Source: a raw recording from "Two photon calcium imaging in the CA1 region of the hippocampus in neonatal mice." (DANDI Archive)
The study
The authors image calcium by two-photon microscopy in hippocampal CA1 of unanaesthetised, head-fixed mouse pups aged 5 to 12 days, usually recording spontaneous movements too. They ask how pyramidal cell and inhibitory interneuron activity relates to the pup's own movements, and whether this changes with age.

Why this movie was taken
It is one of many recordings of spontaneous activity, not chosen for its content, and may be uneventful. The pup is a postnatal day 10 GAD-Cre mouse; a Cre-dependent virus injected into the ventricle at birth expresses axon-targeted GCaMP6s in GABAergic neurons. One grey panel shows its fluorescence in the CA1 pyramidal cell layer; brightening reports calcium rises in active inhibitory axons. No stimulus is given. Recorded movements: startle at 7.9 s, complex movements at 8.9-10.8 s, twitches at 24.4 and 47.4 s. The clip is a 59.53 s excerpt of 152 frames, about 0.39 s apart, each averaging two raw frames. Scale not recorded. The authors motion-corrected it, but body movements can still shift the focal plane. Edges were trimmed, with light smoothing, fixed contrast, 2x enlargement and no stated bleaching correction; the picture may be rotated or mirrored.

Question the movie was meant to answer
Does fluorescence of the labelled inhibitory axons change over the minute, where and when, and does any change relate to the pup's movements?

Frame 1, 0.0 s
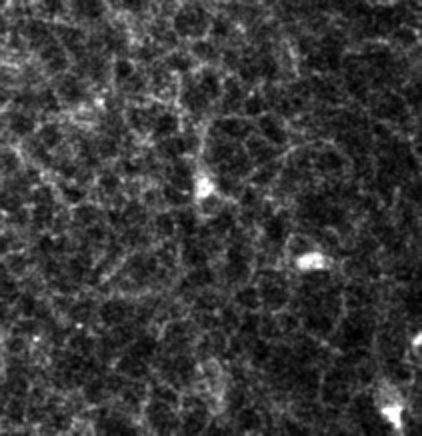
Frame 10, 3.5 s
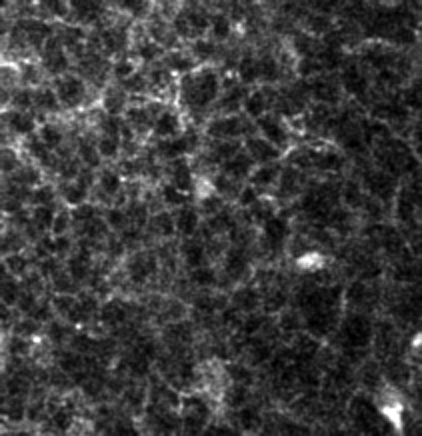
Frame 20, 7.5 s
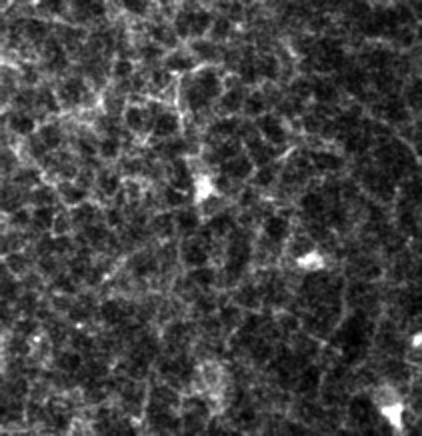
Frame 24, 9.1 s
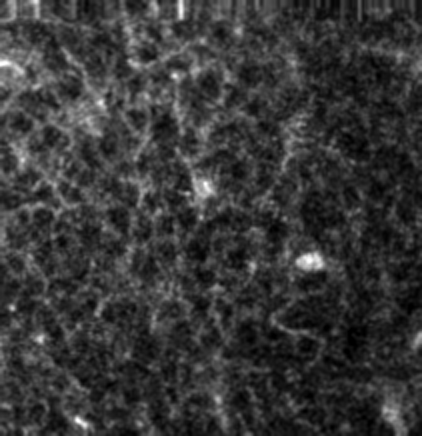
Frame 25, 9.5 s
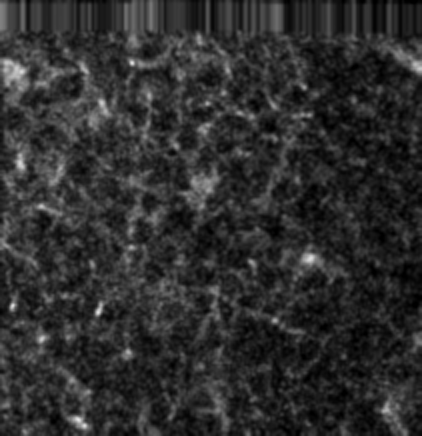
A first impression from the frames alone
Sustained high inhibitory activity ends around the complex movements and decays to a quiet level. Seen: the mesh is bright and slowly climbing until 8.7 s. When it is readable again at 11.4 s it is little more than half as bright, then decays to a quiet level by about 16.5 s while gaps and axons stay recognisable. Known: movement feedback and twitches are usually linked to added activity in the newborn hippocampus. Inference: firing may stop around a bout of movement, a pause or state switch rather than recruitment. There is one event, its onset is hidden by displacement, and the edge cap is much more evident afterwards than before, so the plane or lateral position may not have fully returned.

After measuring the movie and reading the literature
Inhibitory axons dim around one movement bout
In one ten-day-old mouse pup, calcium signal in inhibitory nerve fibres of the hippocampus fell by more than half around one of one filmed bout of movement, but a similar fall came later without image displacement, so a link to movement is unproven.

What cannot be tested comes first. There is no calcium-independent colour, and only one bout met a high level of axon signal. Whether movement ended the activity is therefore open.

The fall itself is there, in 1 of 1 complex bout of this movie. Inhibitory axons around the CA1 pyramidal cells were bright from the start of the excerpt and rose from about 5 s, before the startle at 7.9 s. Mesh signal went from 128 at 8.7 s to 72 at 11.4 s and 49 by 17 s. All 130 tiles and all 5 measured structures fell.

The step is unreadable. From 9.1 s the image decorrelates, to 0.45 at 9.5 s, with an edge cap. At 11.4-13 s it still matches the pre-bout image less well (0.86-0.87) than frames of similar brightness match the later bright episode (0.96). The plane had probably not fully returned until about 13 s.

The later fall is the useful control. The same structures light up at 44-49 s and dim without displacement. Its floor, 51, is close to the 50 after the bout, and the two quiet images correlate at 0.96 after noise correction. Bright-to-quiet similarity is alike for both falls, 0.82 and 0.83. I infer that the lasting fall is mainly lower calcium. Against this, the two bright images correlate at only 0.89-0.93, so a slight change of plane around the bout remains possible.

On movement, the counts are thin. The fall is at the 1st percentile of its movie, but the bout began with signal at the 99th percentile, from which a fall is likely anyway. In a P9 session 0 of 2 bouts left a lasting fall, but those began at ordinary levels, so they neither repeat nor refute it. There, 2 of 3 large falls had no movement onset near the peak. Startles and twitches were followed by rises and falls alike. A twitch at 47.4 s precedes the final decline of the later episode here by about 1 s, which I cannot exclude as related.

An abrupt stop is not supported. Decay was slower after the bout (2.6 s) than after the later episode (1.0-1.2 s), as tapering activity or a settling plane would give.

The source paper reports the opposite average, a rise of axonal signal after movement at P9-10 in three sessions. One bout is an exception to a mean, not a contradiction. Adult CA1 has interneurons active during immobility. In 8 searches I found no report of a fall in pup inhibitory axons around movement, which is a limited search. The decisive test is many bouts against movement-free moments of equal starting level, with a second colour.

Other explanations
1. Plane shift alone for the lasting fall: about 0.1. For: decorrelation to 0.45, edge cap, incomplete match at 11.4-13 s. Against: same floor and same image reached at 52-54 s without displacement. As a contributor to 9.1-10.6 s it is near certain, and likely until 13 s.
2. Chance coincidence of a spontaneous ending with the bout: about 0.45. For: the second fall here has no movement onset from 2 s before to 1 s after its main peak (46.1 s), though a twitch at 47.4 s precedes the final decline by about 1 s; in rec_15974737, 2 of 3 large falls have no movement onset near the peak. At the 99th percentile a fall is expected by regression to the mean. Against: the fall ranks at the 1st percentile of its movie, and 1 of 3 falls in rec_15974737 peaks beside a complex bout.
3. Decay of a response to the startle at 7.9 s or to an earlier movement: about 0.15. For: the paper's average rise after movement. Against: signal was high from 0 s and rose from about 5 s. Movement before the excerpt is not visible.
4. Bleaching, saturation, display: rejected as main cause. Signal returns to 107; saturated pixels under 0.3%.

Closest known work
Nearest: PMC9363116 (opened, passages). Same preparation, age and sensor; average axonal signal rises after movement, while here 1 of 1 bout is followed by a fall. Left as new: a single-bout exception, cause untested.
PMC6850773 (opened, passages): adult CA1 interneurons include cells activated during immobility (citing Arriaga and Han 2017, not opened). Differs in age and in single cells against a field-wide mesh.
PMC9762703 (opened, passages): two-photon imaging of spontaneous CA1 network activity in young mice; the passages read do not treat inhibitory axons around movement.
PMC7318612 (search opening only): z-motion artefacts in awake imaging and a two-colour correction, the control missing here.

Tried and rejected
Movement-locked change against all times in each movie. Complex bouts: 1 of 3 followed by a large fall. After the single twitches and startles the results were mixed: startle in rec_15974737 0.76 (6th percentile, for the reading); in rec_15974732 the startle 1.10, and twitches from 0.47 and 0.50 (27.4, 35.5 s) to 1.63 and 1.69 (55.0, 52.8 s); twitches here 0.94 and 0.70. No consistent direction.
Peak-to-trough falls against movement times: too few and autocorrelated; chance coverage in rec_15974732 is 52%.
Decay speed as proof of an abrupt stop: against it. Tau after the bout (2.6 s) is longer than after the later episode (1.0-1.2 s); the plane may have been settling. Back-extrapolation to 8.3-8.6 s precedes the bout, when signal was still rising, so one exponential does not date the ending.
Sub-pixel registration failed with a software error and was replaced by whole-pixel cross-correlation. Wild-type movies were not opened, as they do not isolate inhibitory axons.
Processing: averaging two raw frames and light smoothing cannot create a fall over several seconds. About 2% of pixels are clipped at black in quiet frames, which would slightly understate the fall. The excerpt starts with the signal already high, so the onset and any earlier movement are unseen. Registration cannot correct depth.

